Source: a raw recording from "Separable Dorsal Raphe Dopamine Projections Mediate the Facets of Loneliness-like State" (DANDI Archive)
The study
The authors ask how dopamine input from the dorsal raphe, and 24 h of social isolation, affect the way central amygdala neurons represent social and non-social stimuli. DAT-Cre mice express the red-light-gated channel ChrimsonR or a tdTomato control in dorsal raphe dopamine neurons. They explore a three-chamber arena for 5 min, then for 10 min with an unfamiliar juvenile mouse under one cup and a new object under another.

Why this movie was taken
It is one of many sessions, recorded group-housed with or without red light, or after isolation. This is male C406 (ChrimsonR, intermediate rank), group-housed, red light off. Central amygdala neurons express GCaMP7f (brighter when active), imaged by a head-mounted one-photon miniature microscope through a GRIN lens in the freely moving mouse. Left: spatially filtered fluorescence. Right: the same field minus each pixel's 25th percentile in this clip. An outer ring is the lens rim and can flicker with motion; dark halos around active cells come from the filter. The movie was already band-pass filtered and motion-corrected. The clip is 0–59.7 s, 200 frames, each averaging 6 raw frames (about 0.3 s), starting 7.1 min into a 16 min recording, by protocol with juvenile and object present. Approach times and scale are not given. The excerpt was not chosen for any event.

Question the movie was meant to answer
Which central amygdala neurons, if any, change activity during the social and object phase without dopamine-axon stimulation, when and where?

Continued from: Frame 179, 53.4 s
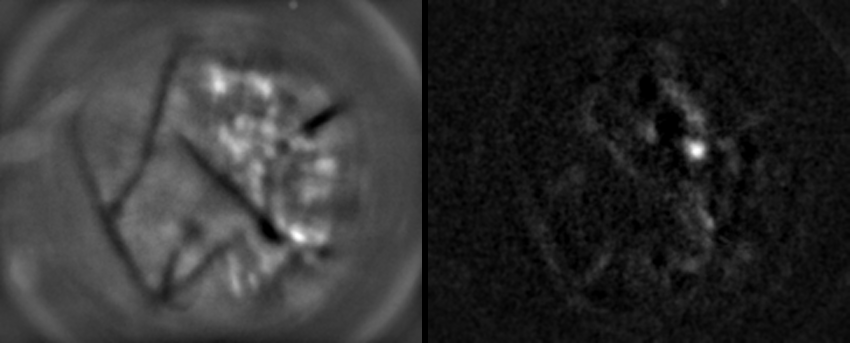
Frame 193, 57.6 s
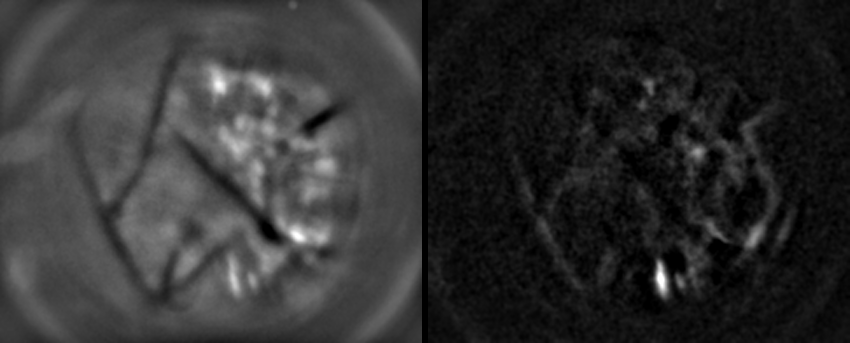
Activity fades beside the short vessel's inner end and returns across the oblique vessel, first in one neuron and then in a small shared recruitment. The first cell stays intense to 54.0 s, then dims smoothly, yet remains above baseline at 57.6 s; tapering firing or slow clearance could explain it.

Across the oblique vessel, a compact neuron emerges by 54.6 s, peaks at about 55.2–55.5 s and is already fading by 56.1 s. It matches the neuron that overlapped the intense compact cell there at 30 s.

Between about 56.1 and 57.0 s several separated sites rise together. The upper-cluster neuron with repeated brief bursts flares at 56.4 s and an upper-edge neuron beside it peaks at 57.0 s. Across the oblique vessel, the lowest of the earlier trio brightens to 57.0 s. Just below the neuron that was fading, another neuron begins a steep climb; the two lie end to end and merge into a bright stripe, stretched near the lens edge. The rounded neuron beyond the oblique vessel's lower end also brightens. Onsets within about a second suggest a common input or release from shared inhibition. Vessel edges and rim sharpen too, so movement or focus probably explains the curved bands and may inflate the rounded signal, but it fits the compact cells poorly.

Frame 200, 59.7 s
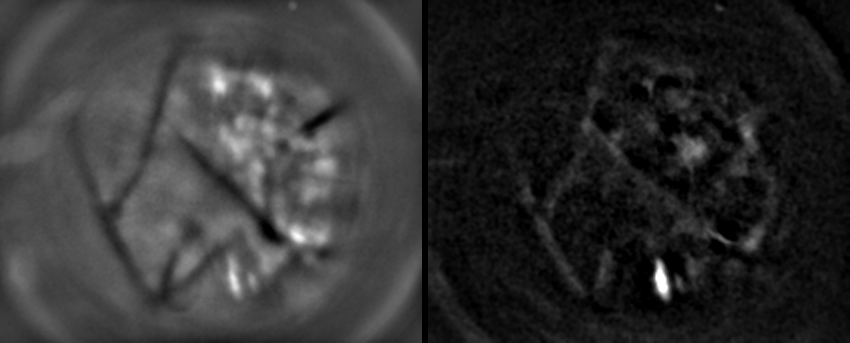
The lower neuron of the stripe across the oblique vessel enters the strongest bout of the clip. Its GCaMP7f signal keeps climbing until about 58.8 s, to well above its 57.6 s level, and then stays high, so spiking probably continued for well over a second after it joined. Its position stays constant while vessel and rim signals come and go, which supports firing rather than movement. The cell and its neighbour stretch in the same direction, which fits optical distortion near the lens edge. That neighbour fades from its 57.0 s peak, as it did after its earlier bouts, so it was a real but brief recruit. The upper-cluster neurons fade too, and the rounded signal beyond the oblique vessel's lower end weakens after about 58.5 s.

The neuron off the short vessel's inner end has stopped declining and stays modestly above baseline. Its halo spreads at 59.1 s, shrinks at 59.4 s and spreads again, so focus or movement is likelier than new neighbours joining.

Across this minute, without axon stimulation, activity passed among small, changing sets of neurons, but no bout can be linked to juvenile or object without the mouse's position.

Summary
The central amygdala is largely GABAergic, and its neurons respond to salient events through local inhibition and long-range inputs. In slices of its lateral part, about 29% of tested connections between neurons were inhibitory, and one cell could halt another's firing (PMC5364643). Here GCaMP7f reported their calcium without driven dopamine-axon activity.

Small, changing sets of neurons took turns being active. Of 32 sites followed, about 15 were clearly raised at 27–30 s and about 2 at 42–45 s. At 0 s a central group and an isolated cell across the oblique vessel were active, then faded. A shared onset at 6.3–6.9 s was brief. From 9.9 s a central neuron became active, joined to about 16.5 s by upper-edge, lower-cluster and other cells, and the ensemble faded by 22.5 s. The central neuron then fired again, nearly alone, until 24.9 s, when the largest shared recruitment began, followed within about a second by cells across the oblique vessel. Different cells there took over from 33.3 s. A compact core beside that vessel led from 36.9 s and outlasted the rest until about 51 s. Three upper-cluster cells re-engaged at 45.6–46.5 s; one, beside the short vessel's inner end, became intense from 50–51 s. A last small recruitment at 56.1–57.0 s left one neuron across the oblique vessel in the strongest bout of the clip.

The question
The movie answers this partly. It shows clearly that neurons change activity without stimulation, and roughly when and where: the central and upper-edge cells and the patch below the short vessel (14.4 s), the shared recruitment (25.8 s), the core beside the oblique vessel (37.2 s) and the cell across it (59.7 s). Tissue movement was very small, so compact signals are mostly neuronal; streaks along vessel edges are not reliable.

It cannot say whether any bout encodes the juvenile or the object, since the mouse's position and approach times are missing. Nor can one light-off minute show what dopamine does. Neurons active for most of the clip would look silent, because their activity would be absorbed into the baseline.

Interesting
1. Most signals rise within one to two seconds and fall smoothly over many, with a typical decay constant of about 7 s. Some neurons repeat their own pace: the central cell fell with about 7.5 and 7.9 s in its two bouts, while a small upper-cluster cell took about 1–3 s each time. Similar slow falls appear in other light-off and light-on clips. Firing may taper, or cells may clear calcium at different speeds; I am sure of the durations but not of the cause. Slice recordings combining spikes and GCaMP7f would separate them.

2. The central neuron's two bouts climb equally steeply, but the second, from 22.5 s, precedes the shared recruitment at 24.9–25.8 s by about two seconds, whereas the first is followed only by staggered joining. It might help trigger that recruitment or simply respond earlier to a common input. I have low confidence in a causal link. Testing whether this order recurs across the session, then stimulating single cells holographically, would address it.

3. One upper-cluster neuron gives brief bursts at about 2.1, 16.5, 32.4, 45.9 and 56.4 s, 10–16 s apart, several of them within a second of other cells' onsets. Intrinsic slow excitability, a recurring input or a repeated behaviour could set this pace. I am fairly sure it is one cell, but five bursts do not establish a rhythm. The full session aligned to the mouse's movements, and slice recordings with synaptic blockers, could tell these apart.

